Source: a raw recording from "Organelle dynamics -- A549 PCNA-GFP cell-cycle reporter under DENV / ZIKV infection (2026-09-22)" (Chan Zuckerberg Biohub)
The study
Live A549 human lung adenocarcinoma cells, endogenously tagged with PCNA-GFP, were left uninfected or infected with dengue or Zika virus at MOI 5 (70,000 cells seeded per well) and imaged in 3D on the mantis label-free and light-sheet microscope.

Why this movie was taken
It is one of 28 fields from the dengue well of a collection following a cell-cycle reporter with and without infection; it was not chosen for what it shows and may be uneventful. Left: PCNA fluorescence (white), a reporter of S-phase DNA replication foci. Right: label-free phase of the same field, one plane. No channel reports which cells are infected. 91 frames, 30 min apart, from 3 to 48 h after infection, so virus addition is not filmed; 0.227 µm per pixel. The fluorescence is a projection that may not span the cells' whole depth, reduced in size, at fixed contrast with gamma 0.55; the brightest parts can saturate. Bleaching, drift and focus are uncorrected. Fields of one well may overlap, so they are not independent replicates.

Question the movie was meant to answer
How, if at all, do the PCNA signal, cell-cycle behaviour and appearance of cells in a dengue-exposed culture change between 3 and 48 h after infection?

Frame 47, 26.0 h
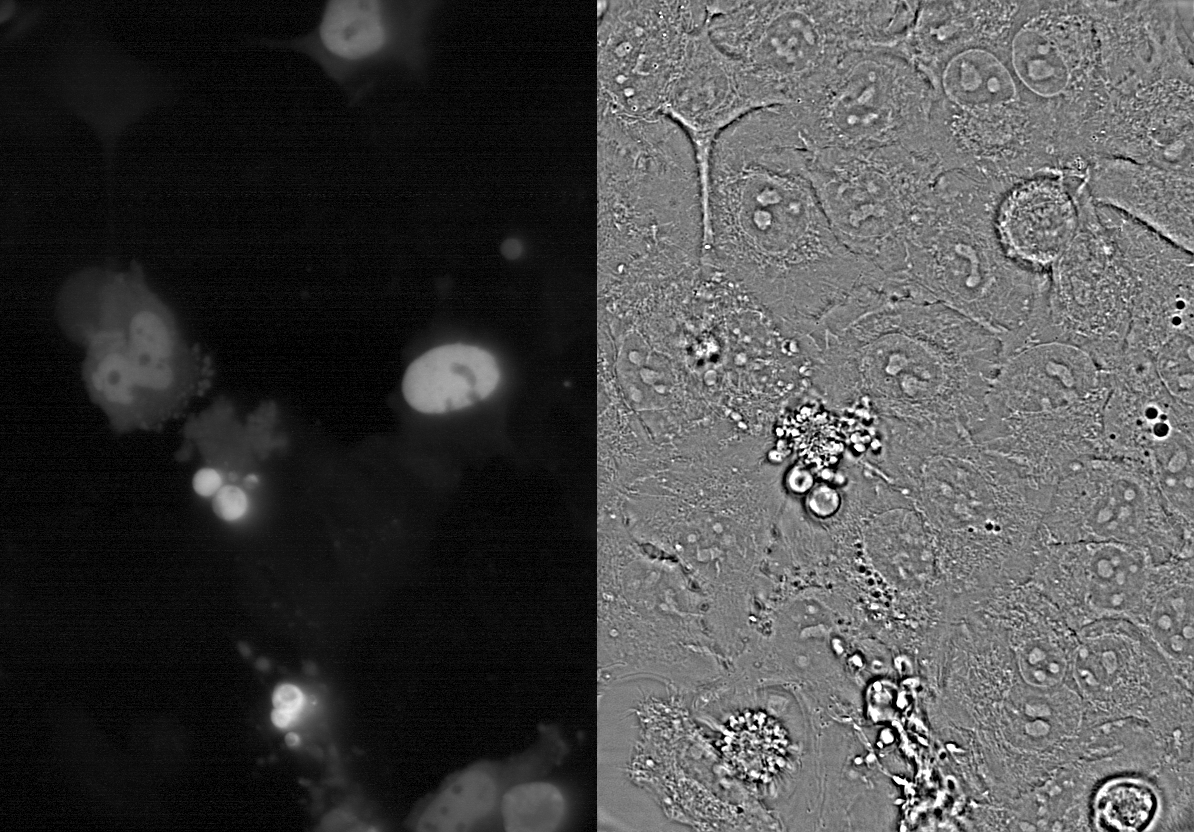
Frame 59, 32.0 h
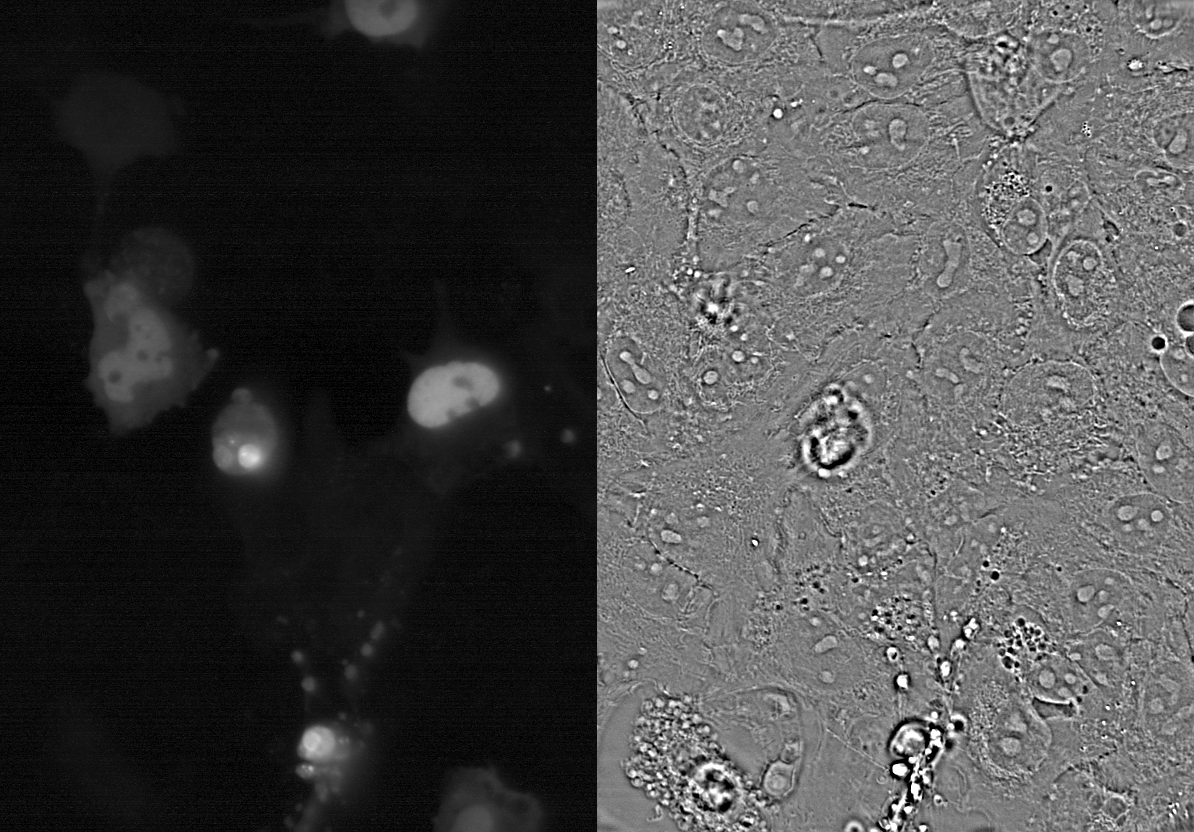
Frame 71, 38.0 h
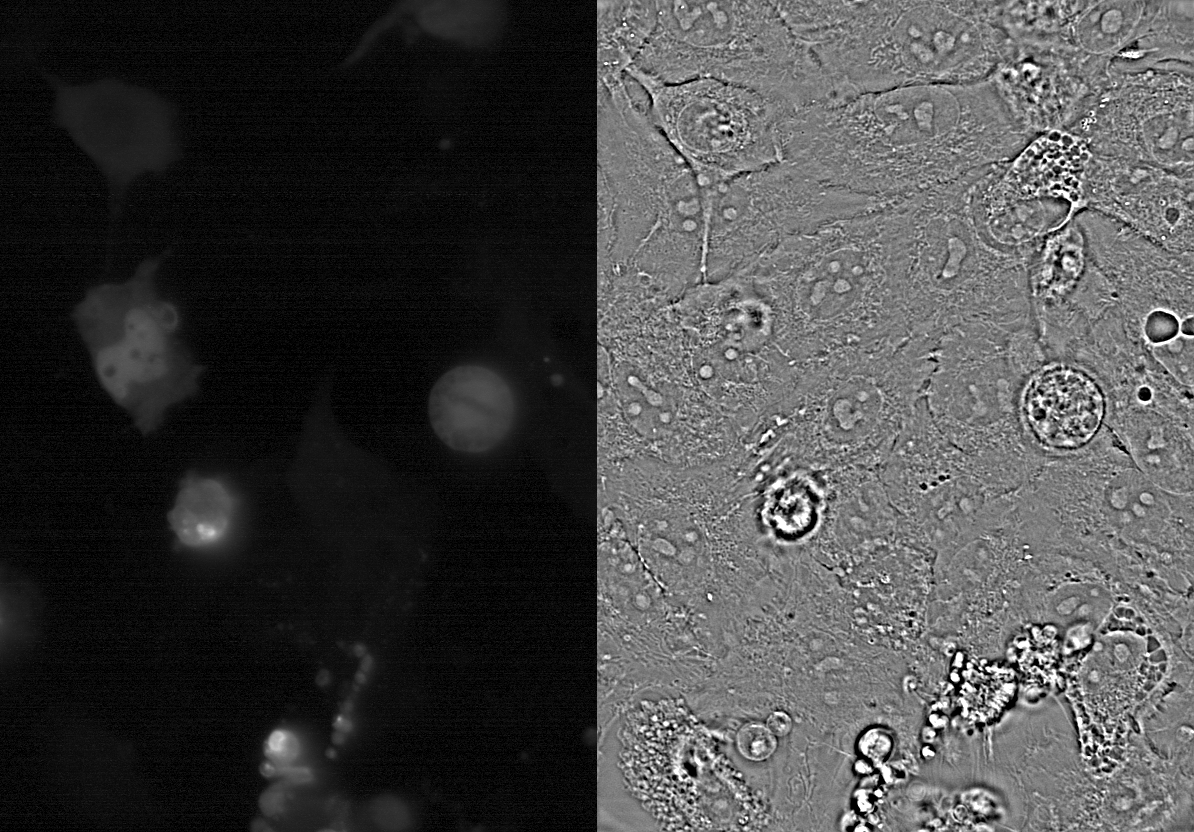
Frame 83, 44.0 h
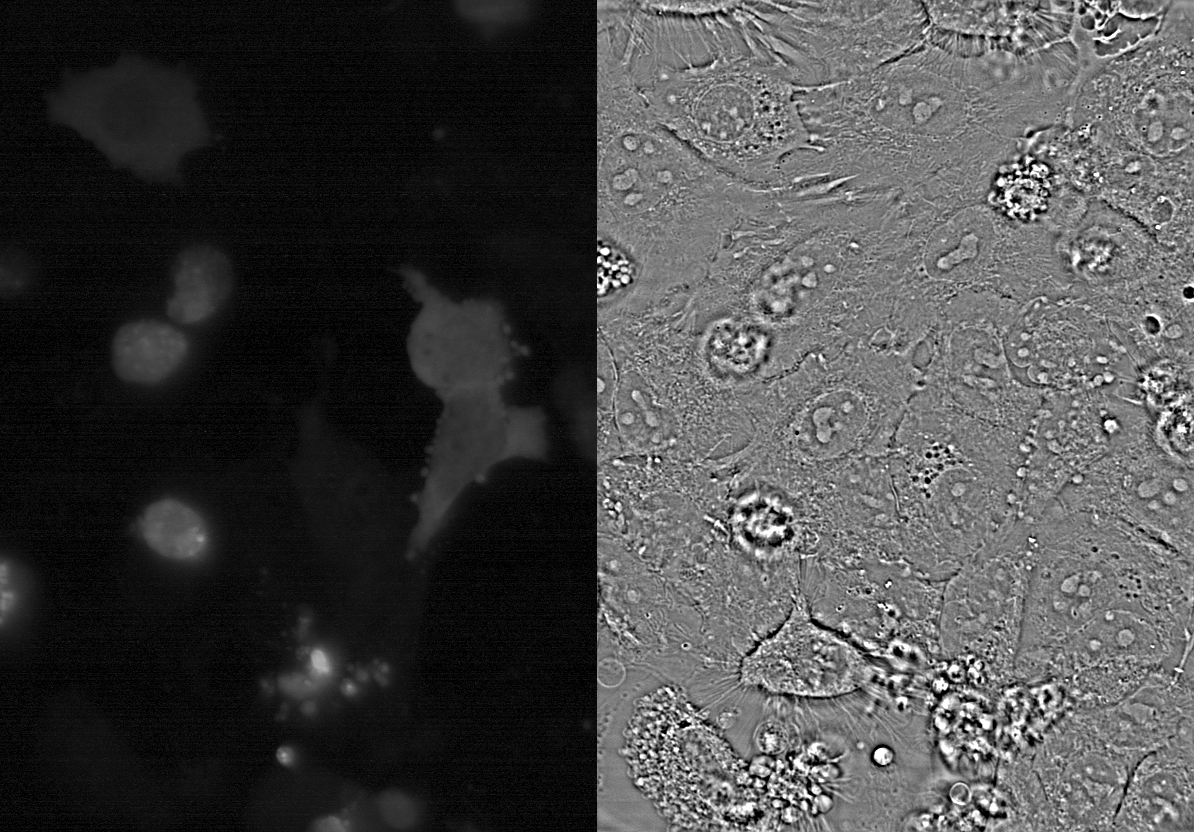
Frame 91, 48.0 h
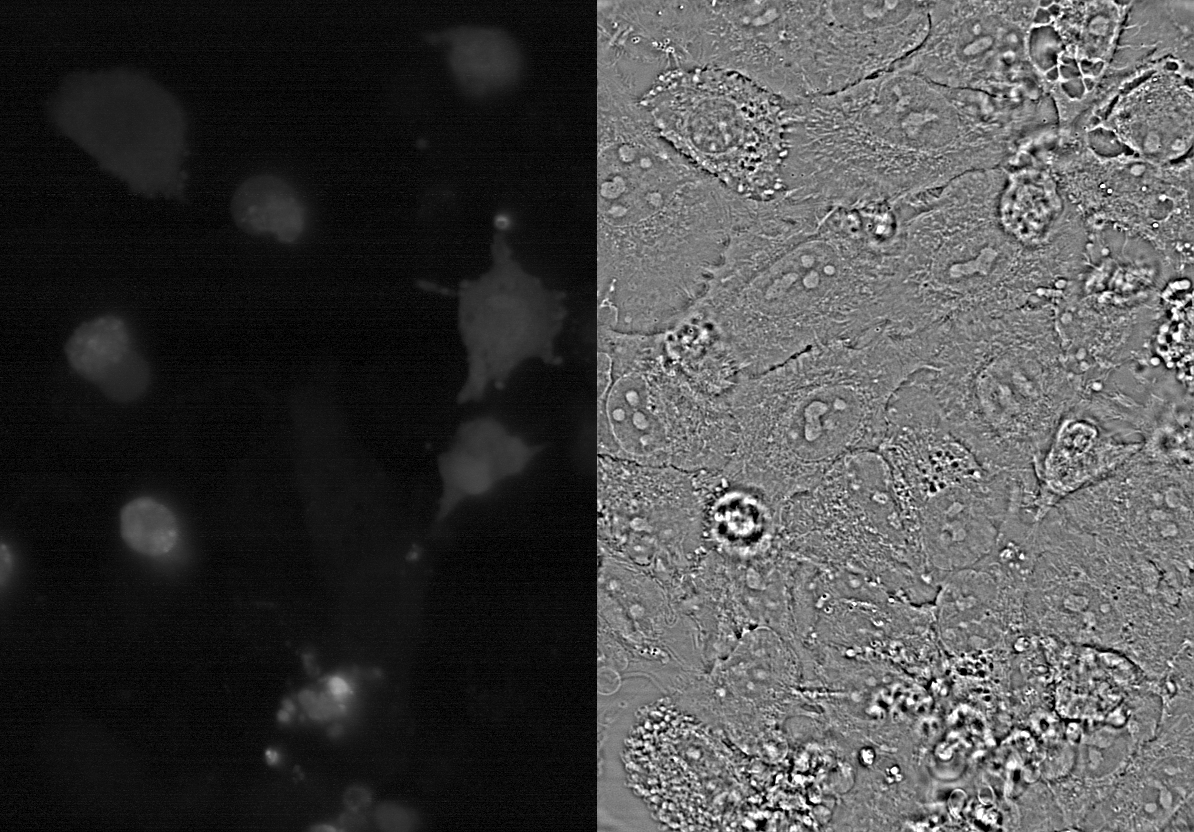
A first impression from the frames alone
Daughters re-form nuclei after a delayed mitosis but do not concentrate PCNA in them. The cell furrows by 38.5 h and phase shows a rounded nucleus in each daughter by about 41 h. PCNA nevertheless stays nearly even across both cells at 42.5-45 h, and the upper daughter still lacks nuclear enrichment at 48 h. The large left cell's daughters in this field had PCNA-enriched nuclei by 10.5 h, within about 0.5 h of furrowing. The delay is therefore far longer than normal re-import. Possible causes are a leaky or poorly importing envelope, loss of nuclear retention, or cell-cycle exit with falling nuclear PCNA. Flavivirus proteases have been reported to damage nuclear-pore proteins, so dengue is a candidate, but infection is unmarked and this is one mother cell.

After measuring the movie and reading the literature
Two late daughters fail to refill nuclei
In one dengue-exposed field, a cell full of vacuoles divided at about 38 h and for some 8 hours neither daughter (one pair) showed the replication protein PCNA gathered in a nucleus, whereas 13 of 14 other measured pairs, with or without virus, had done so within an hour; whether dengue was the cause is untested.

First the limits: this is one mother and two daughters; no channel marks infection, DNA or the envelope; and the single projection may miss depth. Those tests cannot be run on these files.

PCNA leaves the nucleus when the envelope breaks down and is reconcentrated as daughters rebuild nuclei. The early division in this field does this within half an hour. The late one does not. Its mother kept bright nuclear PCNA until 36.5 h although large vacuoles ringed its cytoplasm. PCNA dispersed at 37 h, a plate-like band was visible to 38 h, and two lobes appeared at 38.5 h. For the next 8 h neither daughter shows a nuclear-shaped bright region. The peak-to-surround ratio is 1.23-1.51 at frames 80-88, against 1.49-3.59 in 13 of 14 comparator pairs at 0.5-1 h. The ranges touch, and the late pair reads 1.59-1.78 at frames 74-76, where vacuoles and thick cytoplasm make bright areas, and 1.64 (upper) at frame 91. The claim therefore rests on images plus ratio, not ratio alone.

Two parts of the first account change. Phase does not prove that nuclei re-formed: round mottled bodies lie among vacuoles at 40-41.5 h, with no clear outline later. And at 47 h a compact bright body appears in the lower daughter as it contracts, either late filling or dying.

Repeats: the persistent form was seen in 0 of 5 other movies. One dengue pair (0056, 9.5 h) was slow and recovered. Among measured pairs, 2 of 6 dengue, 0 of 7 uninfected and 0 of 2 Zika were slow or unfilled; this difference may be chance. I measured selected visible divisions, and this was the only dengue division measured after 38 h, so virus, time and sickness cannot be separated.

Best reading: a vacuolated cell left mitosis without a nucleus able to gather or hold PCNA (delay real, about 0.7; dengue as cause, about 0.3). Missegregated chromatin, non-viral sickness, or a nucleus hidden by the projection remain open. Signal totals do not settle whether PCNA was conserved.

Nearest opened paper: dengue protease alters nucleoporins in fixed Huh7 cells (PMC7354628); failed nuclear reassembly is known in flies (PMC11379398). Left as new is a live post-division case in a dengue-exposed culture, not found in a limited search. The record reports no result. The deciding check is the archive's 3D data and virtual nuclear stain, then all late divisions in its 84 fields.

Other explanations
(1) Nuclei present but hidden: the archive's projection may not span the cell and can blend thick cytoplasm over a thin nucleus; about 0.2. Against: nuclei are visible in the same projection in 13 of 14 other pairs, and the late pair is spread by 43-46.5 h. Not excludable without z data. (2) Chromosome missegregation or fragmented chromatin, so no single nucleus; about 0.3, overlapping the main reading. For: no clear outline after frame 80, scattered phase-bright blobs. Against: plate-like band and two similar lobes. (3) Ordinary dim early G1 or exit to quiescence; about 0.07. Against: 7 of 7 control pairs were nuclear by 1 h. (4) General sickness, light damage or vacuolar death without a viral cause; about 0.35 as the cause. For: many dying cells nearby. Against: two measured uninfected pairs after 43 h were prompt, though both are in one field. (5) Dim diffuse cells (main upper left, 0056 bottom) also lack nuclear enrichment, but here the mother had bright nuclear PCNA.

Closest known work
Nearest opened: PMC7354628 (passages): dengue and Zika NS2B3 alters Nup153, Nup98, Nup62/TPR and the nuclear envelope in Huh7, fixed samples, 24 h. Same: flavivirus effect on nuclear transport machinery. Differs, and what is left as new: a live, post-division failure or delay of PCNA nuclear accumulation in an A549 dengue-exposed culture (one mother, infection unmarked). PMC11379398 (passages): defective nuclear reassembly after mitosis in Drosophila; it cites ANKLE2 as a Zika target. Same: bad nuclei after division. Differs: fly, no virus. Not opened beyond search openings: PMC3966871 (nuclear/cytoplasmic proteomics of dengue-2 A549; whether PCNA is listed was not checked), PMC11123513, PMC7289584, PMC13392929.

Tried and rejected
Hand-placed N/C points in a check misfired: some uninfected daughters read 0.81-1.15 and one dengue daughter 11.74 because points lay off the nucleus or cell; these are discarded for the common ring metric, and are disclosed because taken literally they would count against the controls. The bright uninfected pair at frame 84 was judged by eye only (nuclei by frame 86) and is not counted; nor is 0056's other pair at frame 13. Whole-mask P95/median does not separate G2 (1.42-1.87) from late cells (1.26-1.54) well. 'Always within 0.5 h' rejected: the 0056 pair reads 1.40/1.32 at +1 h, 1.30/1.65 at +2 h, 1.63/2.40 at +4 h and 2.47/1.97 at +9 h. My earlier statement that the signal total rules out loss or bleaching is withdrawn as too strong. 'Saturating' mother nucleus corrected to 'bright': that came from the viewing gain.

